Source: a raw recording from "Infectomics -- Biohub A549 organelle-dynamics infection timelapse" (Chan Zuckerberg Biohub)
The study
The archive films live human A549 lung adenocarcinoma cells carrying fluorescent organelle reporters, uninfected or infected with Zika or dengue virus, on a combined label-free and light-sheet microscope. This experiment has 8 uninfected fields and 8 dengue fields.

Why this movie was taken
It is one of many recordings in a survey of organelle dynamics during infection, not picked for any event. Dengue virus was added at MOI 5; this is well B2. Top: fluorescence, green = TOMM20 (mitochondria), an archive projection that may not span the cells' whole depth, gamma 0.7, brightest parts can saturate. Bottom: label-free phase of the same field, a single plane. A viral sensor (magenta) is listed, but this well shows only background in it, so its cells appear to lack it and no channel tells which cells are infected. 125 frames, 10 min apart, from 4 h to 24.67 h after infection (taking the archive's time as that of the first frame); 0.185 µm per pixel. Contrast is fixed; bleaching, drift and focus are uncorrected. Other fields of this well may overlap it.

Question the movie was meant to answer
Do the mitochondrial network and the shape, number and condition of the cells change over these hours of dengue exposure, and does any change differ from uninfected controls?

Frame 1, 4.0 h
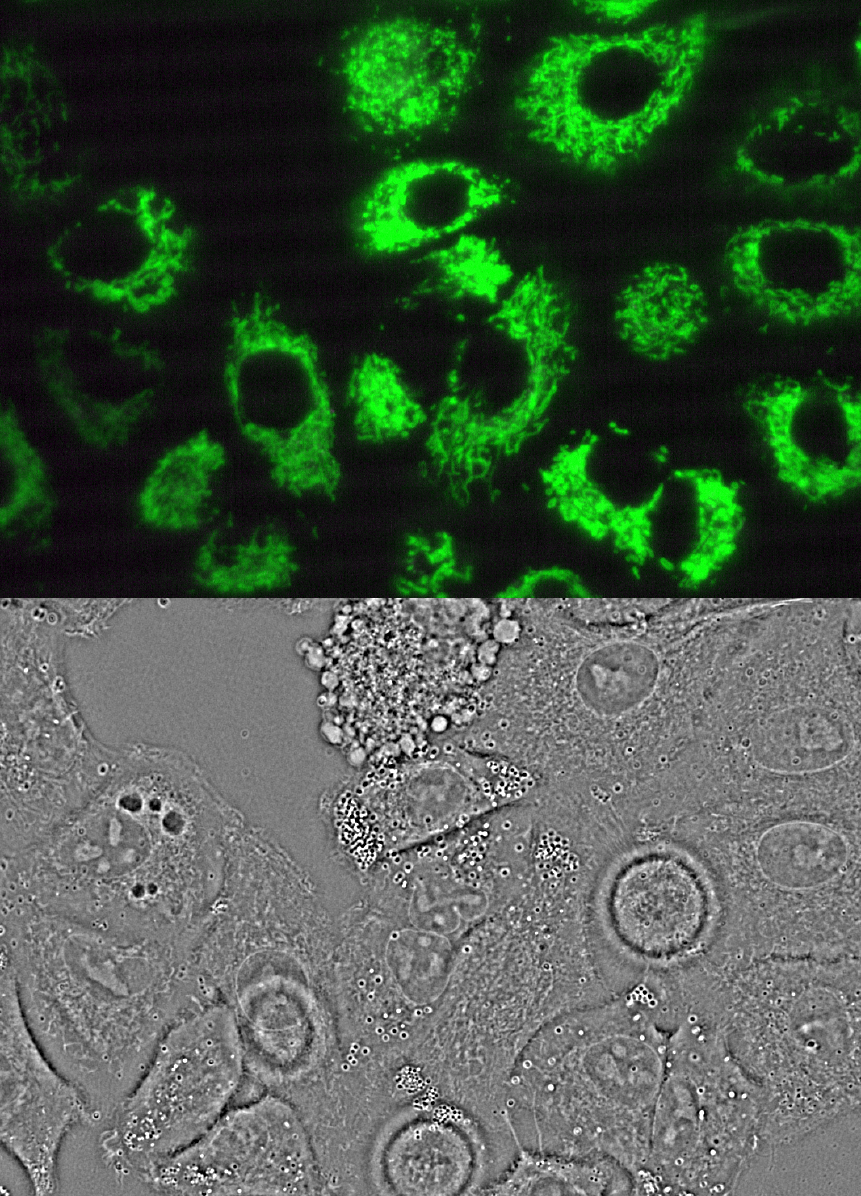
These A549 cells form a nearly continuous epithelial sheet, and TOMM20, a receptor of the protein-import complex in the outer mitochondrial membrane, outlines their mitochondria. These organelles make ATP, host antiviral signalling through MAVS and help decide whether a cell dies; fusion and fission set their shape, and microtubules spread them around the nucleus. Dengue virus enters by endocytosis and replicates on ER membranes. Other work reports both mitochondrial elongation and fragmentation during infection, so the movie asks whether the network or cell survival shifts.

At 4 h, entry and early translation are probably under way in infected cells, but nothing here identifies them. Most cells look intact, flat and attached, with clear nuclei and nucleoli, and their mitochondria crowd around the nucleus. The networks already differ: a large central cell has long filaments, whereas some neighbours hold dense, chunkier mitochondria. Brightness differences may reflect reporter expression as much as mitochondrial mass. A rounded cell right of centre, with mitochondria scattered throughout and no evident nucleus, is probably in mitosis. A granular, blebbed cell near the top is probably dying, and a vesicle-packed cell lies beside it. This early damage cannot be assigned to dengue without controls, so it serves as the baseline.

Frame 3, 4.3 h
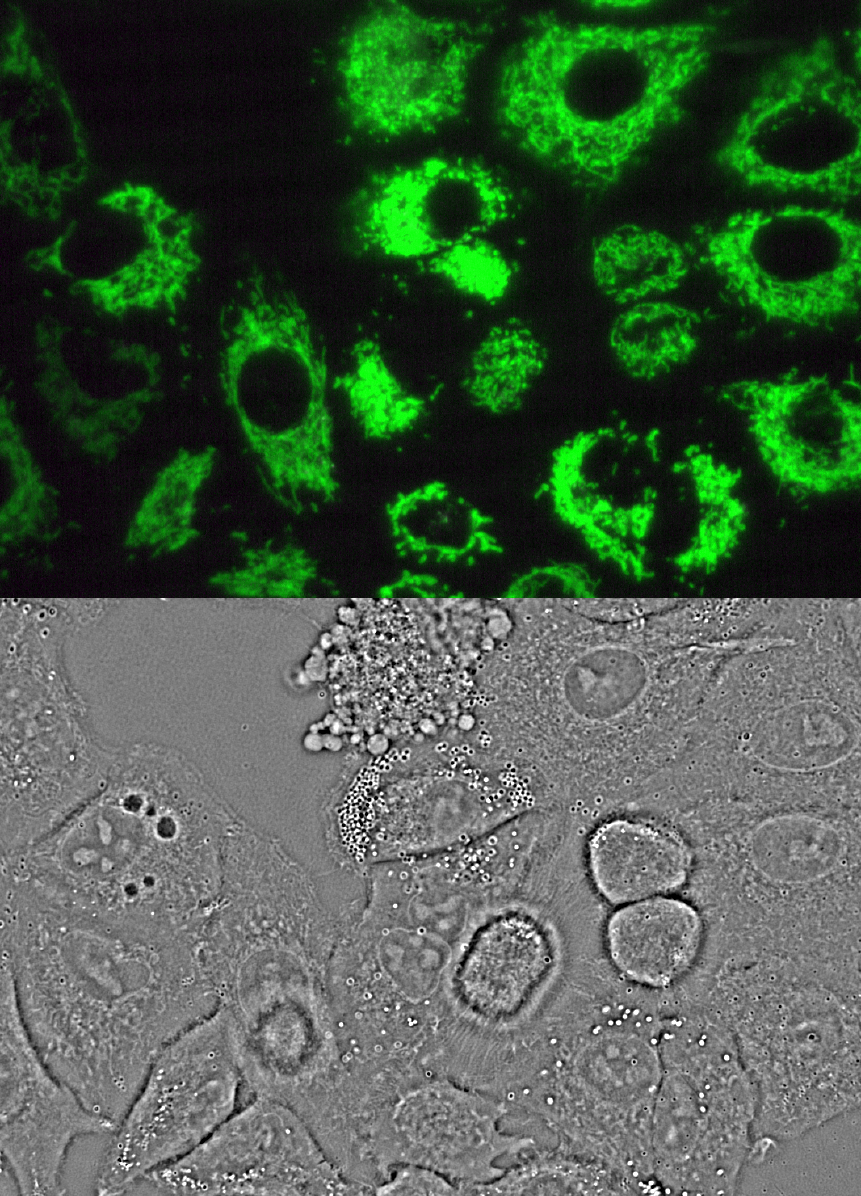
The sheet is still proliferating. The rounded cell right of centre, suspected to be mitotic, has divided: by 4.2 h it is two daughters sharing its mitochondria roughly evenly, and by 4.3 h mitochondria skirt a clear zone in each, probably the segregated chromosomes or reforming nuclei.

The large central cell is meanwhile rounding up, probably entering mitosis. It contracts sharply within 10 minutes, leaving fine retraction fibres anchored to the substrate, and its long filaments become a compact cloud of shorter mitochondria. In other cells, CDK1 activates the fission protein Drp1 at this stage, so this shortening need not be viral; rounding also packs the network together.

The round cell at the lower edge blebs and then flattens, its mitochondria settling around a clear centre, which suggests post-mitotic respreading rather than death. Mitochondria in the vesicle-packed cell look more punctate, possibly early stress, but a focus change makes that uncertain. The blebbed cell above it persists.

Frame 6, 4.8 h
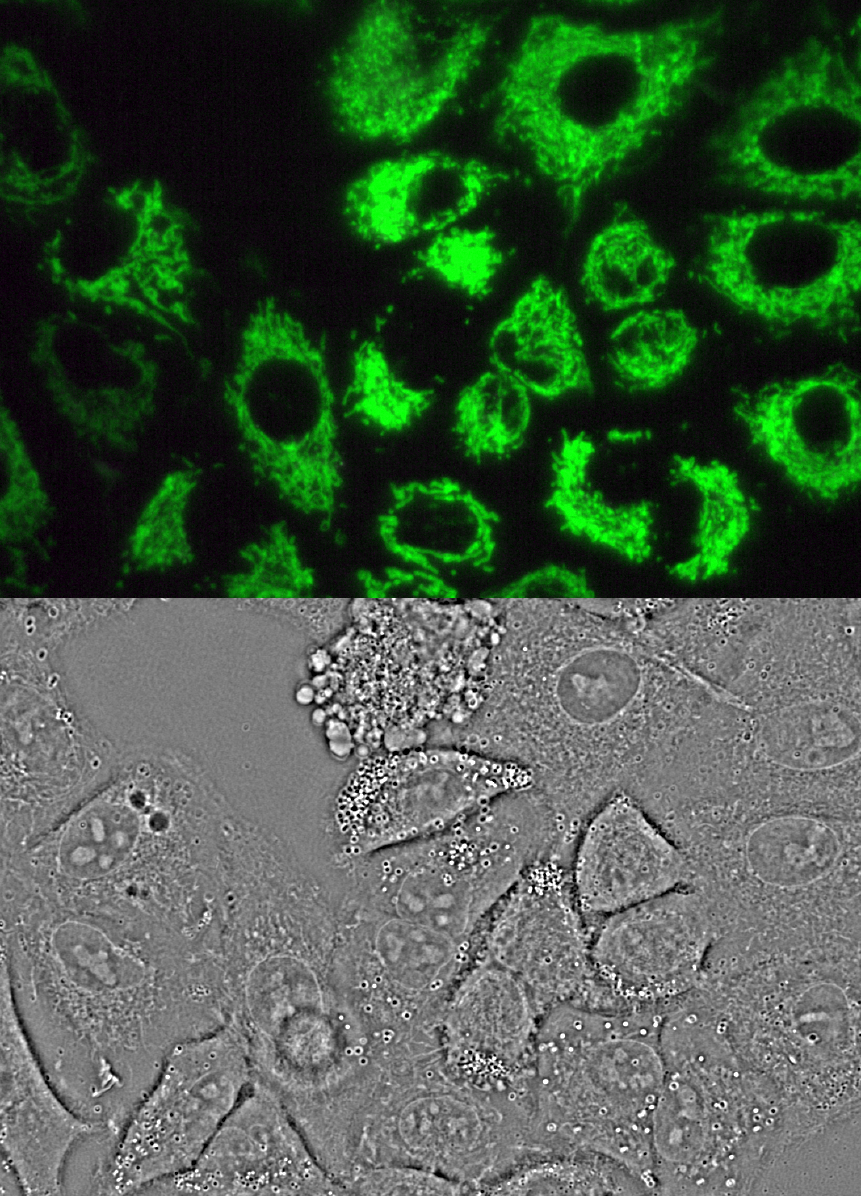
The large central cell completes mitosis, so its earlier rounding was not virus-induced damage. It splits into two daughters within 10 minutes of the last note, so at 4.3 h it was probably already near anaphase rather than just entering mitosis. Both daughters inherit a share of the mitochondria and flatten by 4.8 h, while bright granules collect at their far ends, away from the shared border. The compact mitochondria loosen into longer, aligned filaments around clear zones, probably reforming nuclei. In other cells, falling CDK1 activity lets fusion regain ground after division, which fits here, although flattening also makes filaments easier to resolve.

The earlier daughter pair also respreads, becoming angular but staying in contact. The flattening cell near the lower edge now has nucleoli and longer mitochondria ringing its nucleus, supporting return to interphase.

The vesicle-packed cell draws in its margins but keeps its nucleus, and its mitochondria look no more punctate, which weakens the stress reading. The blebbed cell persists.

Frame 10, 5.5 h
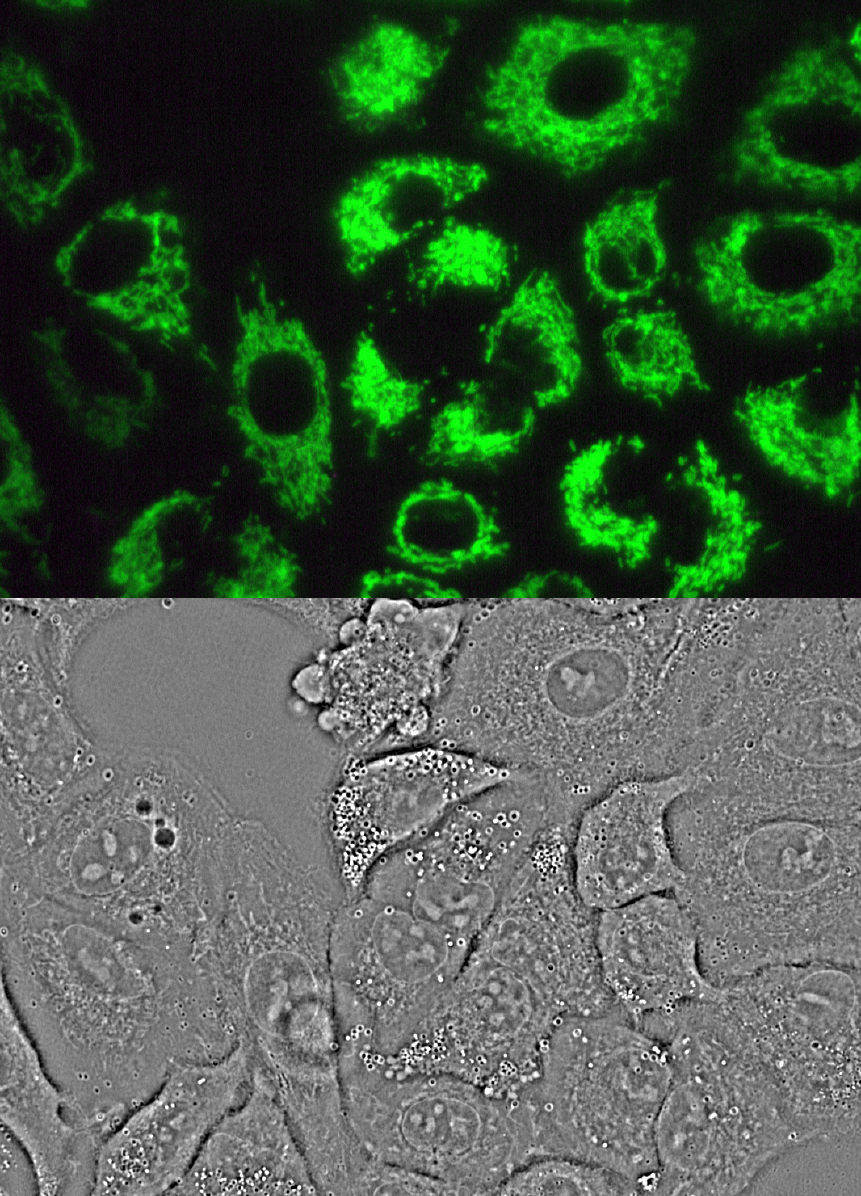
The newest daughters, from the large central cell, are re-entering interphase. They flatten until their border is hard to see, and nucleoli appear in their nuclei, so ribosomal RNA synthesis has probably resumed. Their mitochondria, which at 4.8 h wrapped each nucleus, shift over about 30 minutes into crescents on the sides away from the sister, leaving the two nuclei close together. Microtubule motors probably drive this as the interphase array re-forms; flattening over the nuclei may contribute. The mitochondria remain largely filamentous. The crescent-bearing pair below has a similar arrangement, so asymmetric packing alone is not evidence of infection. In the earlier daughters, mitochondria extend into newly formed points.

The blebbed cell near the top smooths to one large bulge by 5.0 h, then blebs again and contracts, its mitochondria packing into a compact mass. Its actomyosin cortex is therefore still active, so death remains possible but is less certain than first suggested. The vesicle-packed cell extends a new pointed margin and keeps its nucleus, which argues against imminent collapse.

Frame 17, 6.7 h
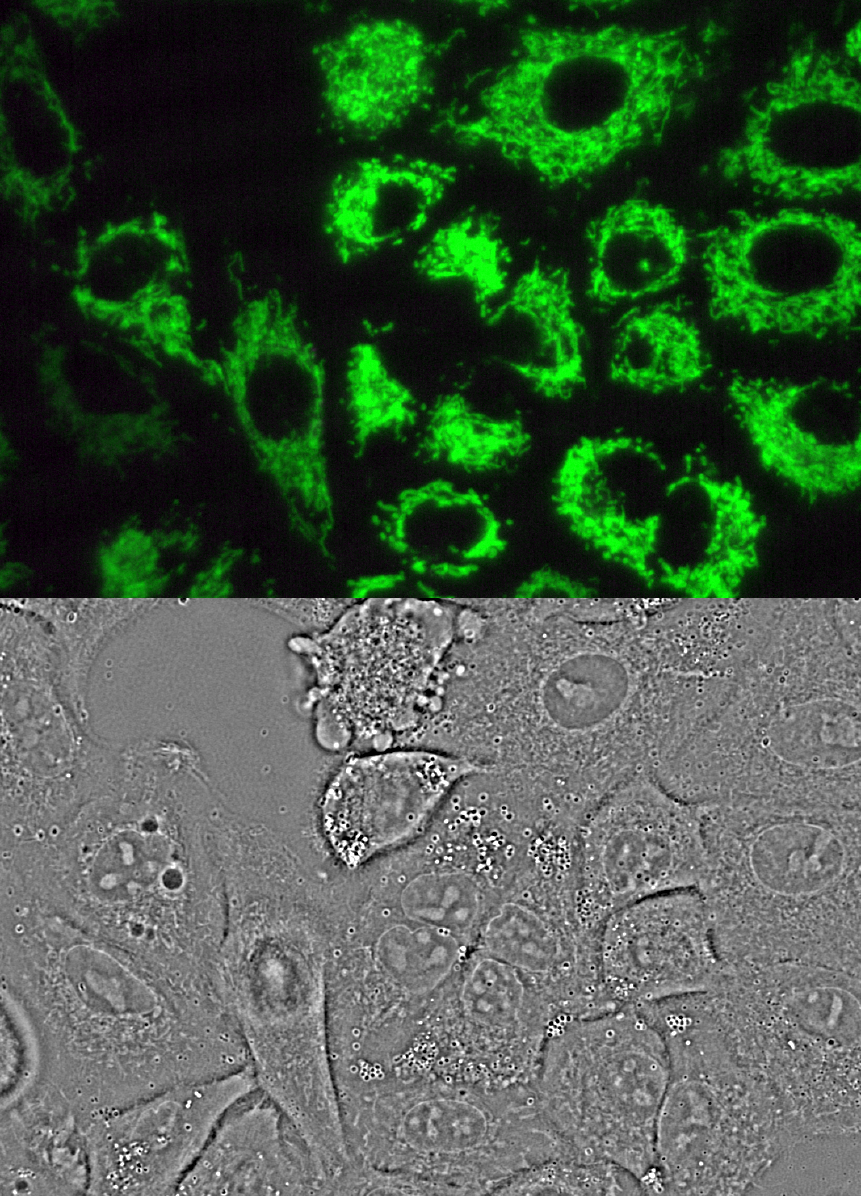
The recently divided cells keep settling into interphase rather than showing a common response to virus. The earlier daughters, pinched and angular at 5.5 h, broaden from about 6.3 h; the upper one loses its thick edges and its nucleoli stand out, while the lower one lags. Renewed adhesion and actin-driven spreading probably drive this. In the crescent-bearing pair near the lower edge, mitochondria extend further around each nucleus, so that packing is reversible. The newest daughters keep theirs beside their closely spaced nuclei, so redistribution is not synchronous.

The vesicle-packed cell withdraws its lower point, mostly after 6.5 h, and becomes compact, with mitochondria ringing its nucleus. Lost adhesion or stress could explain this, but its nucleus persists. The blebbed cell re-expands while still blebbing, and its mitochondria spread with it, so it has not undergone terminal collapse.

Most other networks remain filamentous, with no field-wide fragmentation that would suggest a shared dengue effect.

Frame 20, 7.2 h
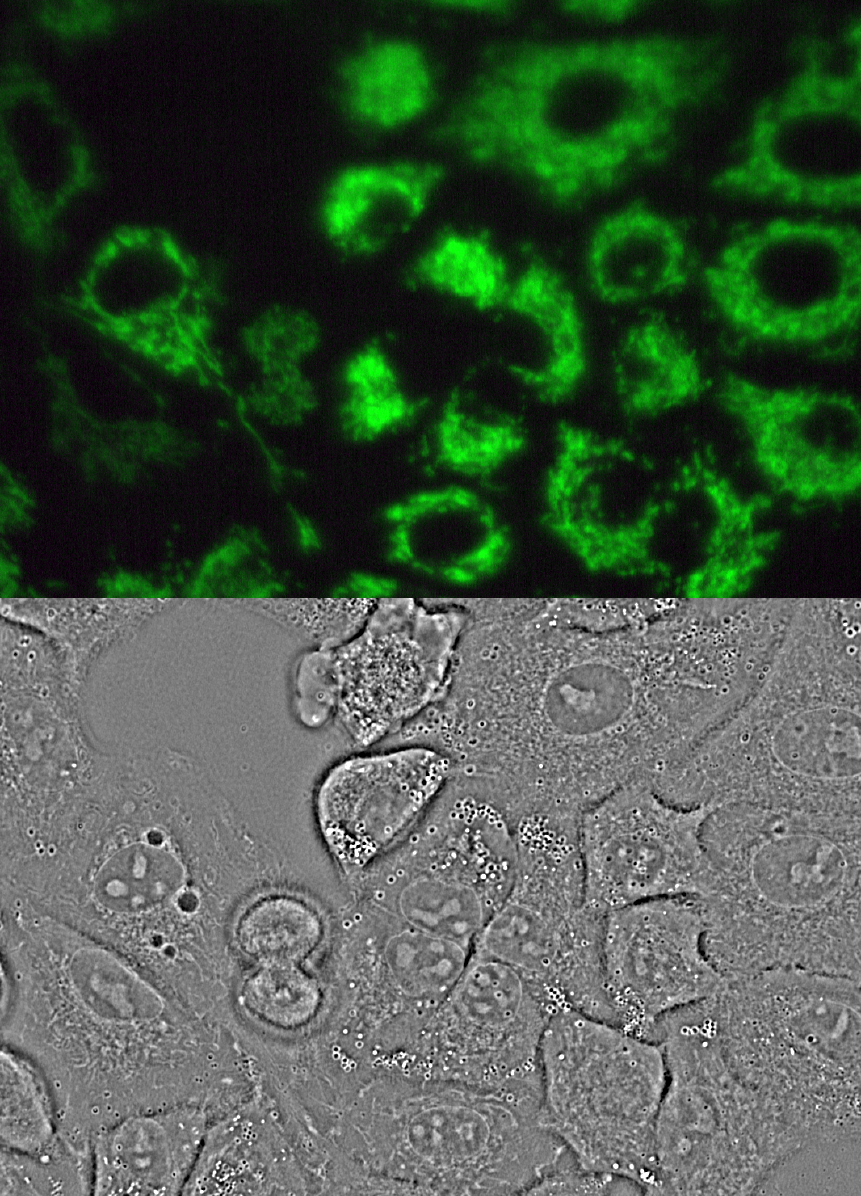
Another cell divides, so proliferation continues during dengue exposure. The spindle-shaped cell beside the newest daughters pulls in its ends by 6.8 h, is round by 7.0 h and forms two furrowed lobes by 7.2 h. A ringed, rounded body about 13 µm across, distinct from the nucleus, has overlain this cell since 4 h; at 6.7 h it hides the nuclear outline, so chromatin condensation cannot be read there. The body could be a rounded cell lying on the spindle cell or engulfed by it. Actomyosin tension and adhesion loss would drive the rounding, with a contractile ring then making the furrow. Its mitochondria spread through the sphere as short threads by 7.0 h and enter both lobes, securing inheritance. A few filaments remain along its former tail, probably stranded in a retained process, although the left-hand neighbour could own them.

The blebbed cell contracts again and gathers its small blebs into a large bulge by 7.2 h, so its cortex still cycles. The earlier daughters' edges thicken again, suggesting their spreading is reversible. The widespread loss of mitochondrial detail at 7.2 h is defocus, not fragmentation or depolarisation.

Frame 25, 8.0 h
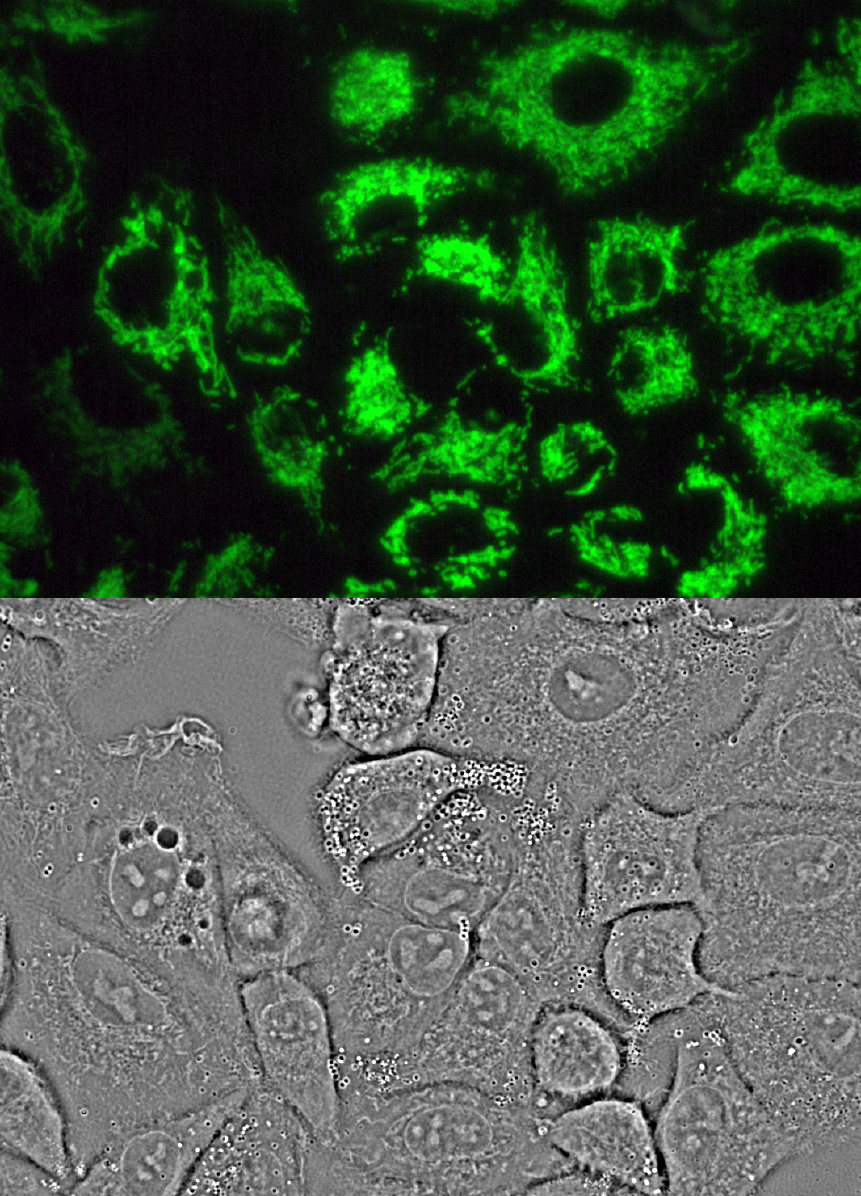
Cell division continues. The left cell of the crescent-bearing pair, below the earlier daughters, turns angular, is round by 7.3 h with no interphase nucleus visible, and cleaves by 7.7 h into two blebbing daughters. One is still rounded at 8.0 h, while the other is spreading. Its mitochondria become short, separate pieces on rounding and are shared between both daughters, as expected of mitotic Drp1-driven fission, so this local fragmentation is not evidence of dengue.

The spindle-shaped cell's daughters flatten much faster, elongating by 7.3 h. The upper one carries the ringed, rounded body by 8.0 h, and its mitochondria skirt it. The lower one's mitochondria reach along the former tail by 8.0 h as the stranded filaments disappear, which suggests that the process was reoccupied.

Their left-hand neighbour ruffles into the cell-free gap from 7.5 h, while the dark, round vacuoles it has carried beside its nucleus since 4 h roughly double in total area between 7.5 and 8.0 h. Ruffling may be feeding macropinocytosis, although these could be other swollen endosomes.

The vesicle-packed cell extends a granule-laden margin, and its mitochondrial ring opens into a crescent, so its contraction was reversible. Sharp filaments from 7.3 h confirm that the earlier blur was defocus.

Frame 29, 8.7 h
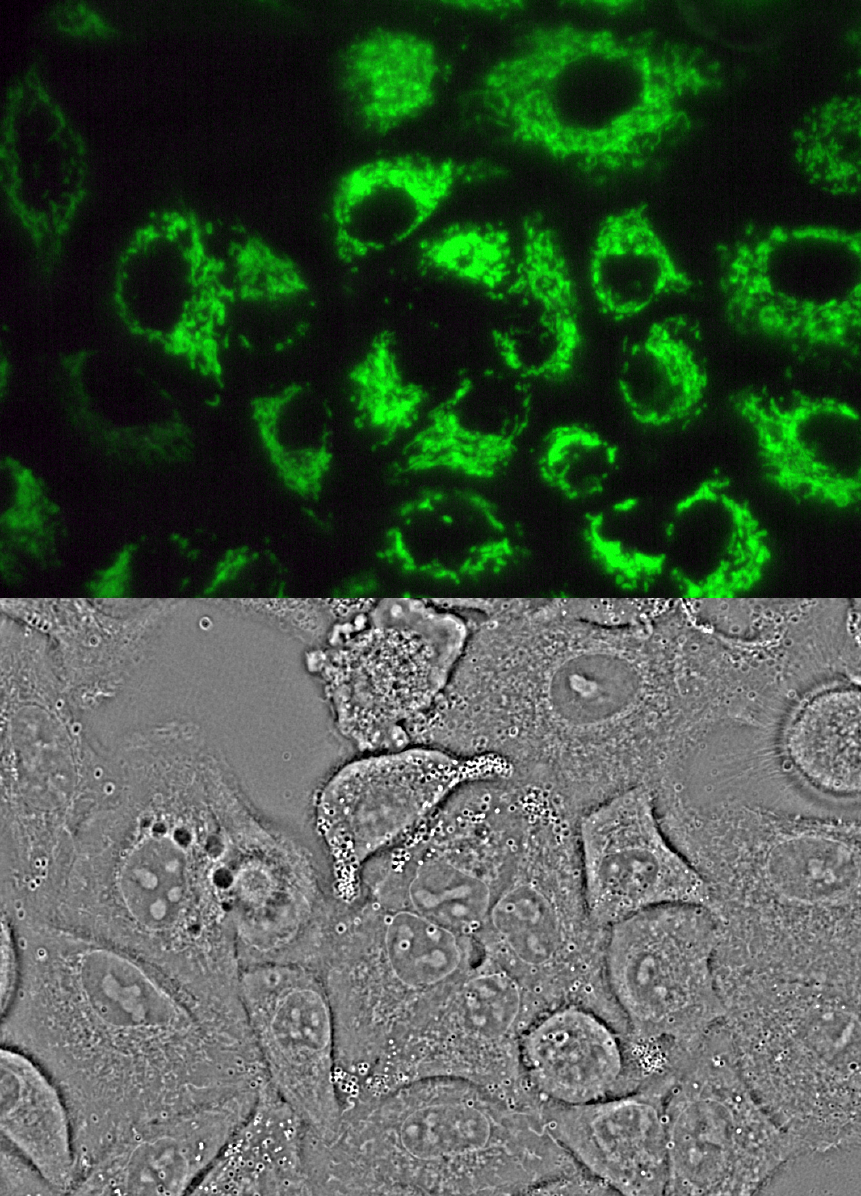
Another cell is rounding up, probably to enter mitosis, so the sheet is still proliferating. The large flat cell at the right margin keeps its shape until 8.3 h, tapers by 8.5 h and is nearly spherical by 8.7 h, leaving fine retraction fibres. Its mitochondria lose their nuclear clearing and scatter as short pieces, consistent with nuclear-envelope breakdown and mitotic fission, though chromosomes are not resolved.

The most recent daughters remain out of step: the lower one flattens and shows nucleoli, while its sister is still rounded. In the earlier daughters, the lower cell now spreads as the upper one becomes angular, and mitochondria clear from over both nuclei. The spindle cell's upper daughter keeps the ringed body that overlay its mother, and its mitochondria gather to one side of it, as if displaced by an engulfed or overlying cell.

The vacuolated cell's ruffle disappears by 8.5 h, but its vacuoles persist, which fits macropinocytosis without proving it. The blebbed cell re-expands, still blebbing. Networks remain diverse, with no shared dengue-like change.

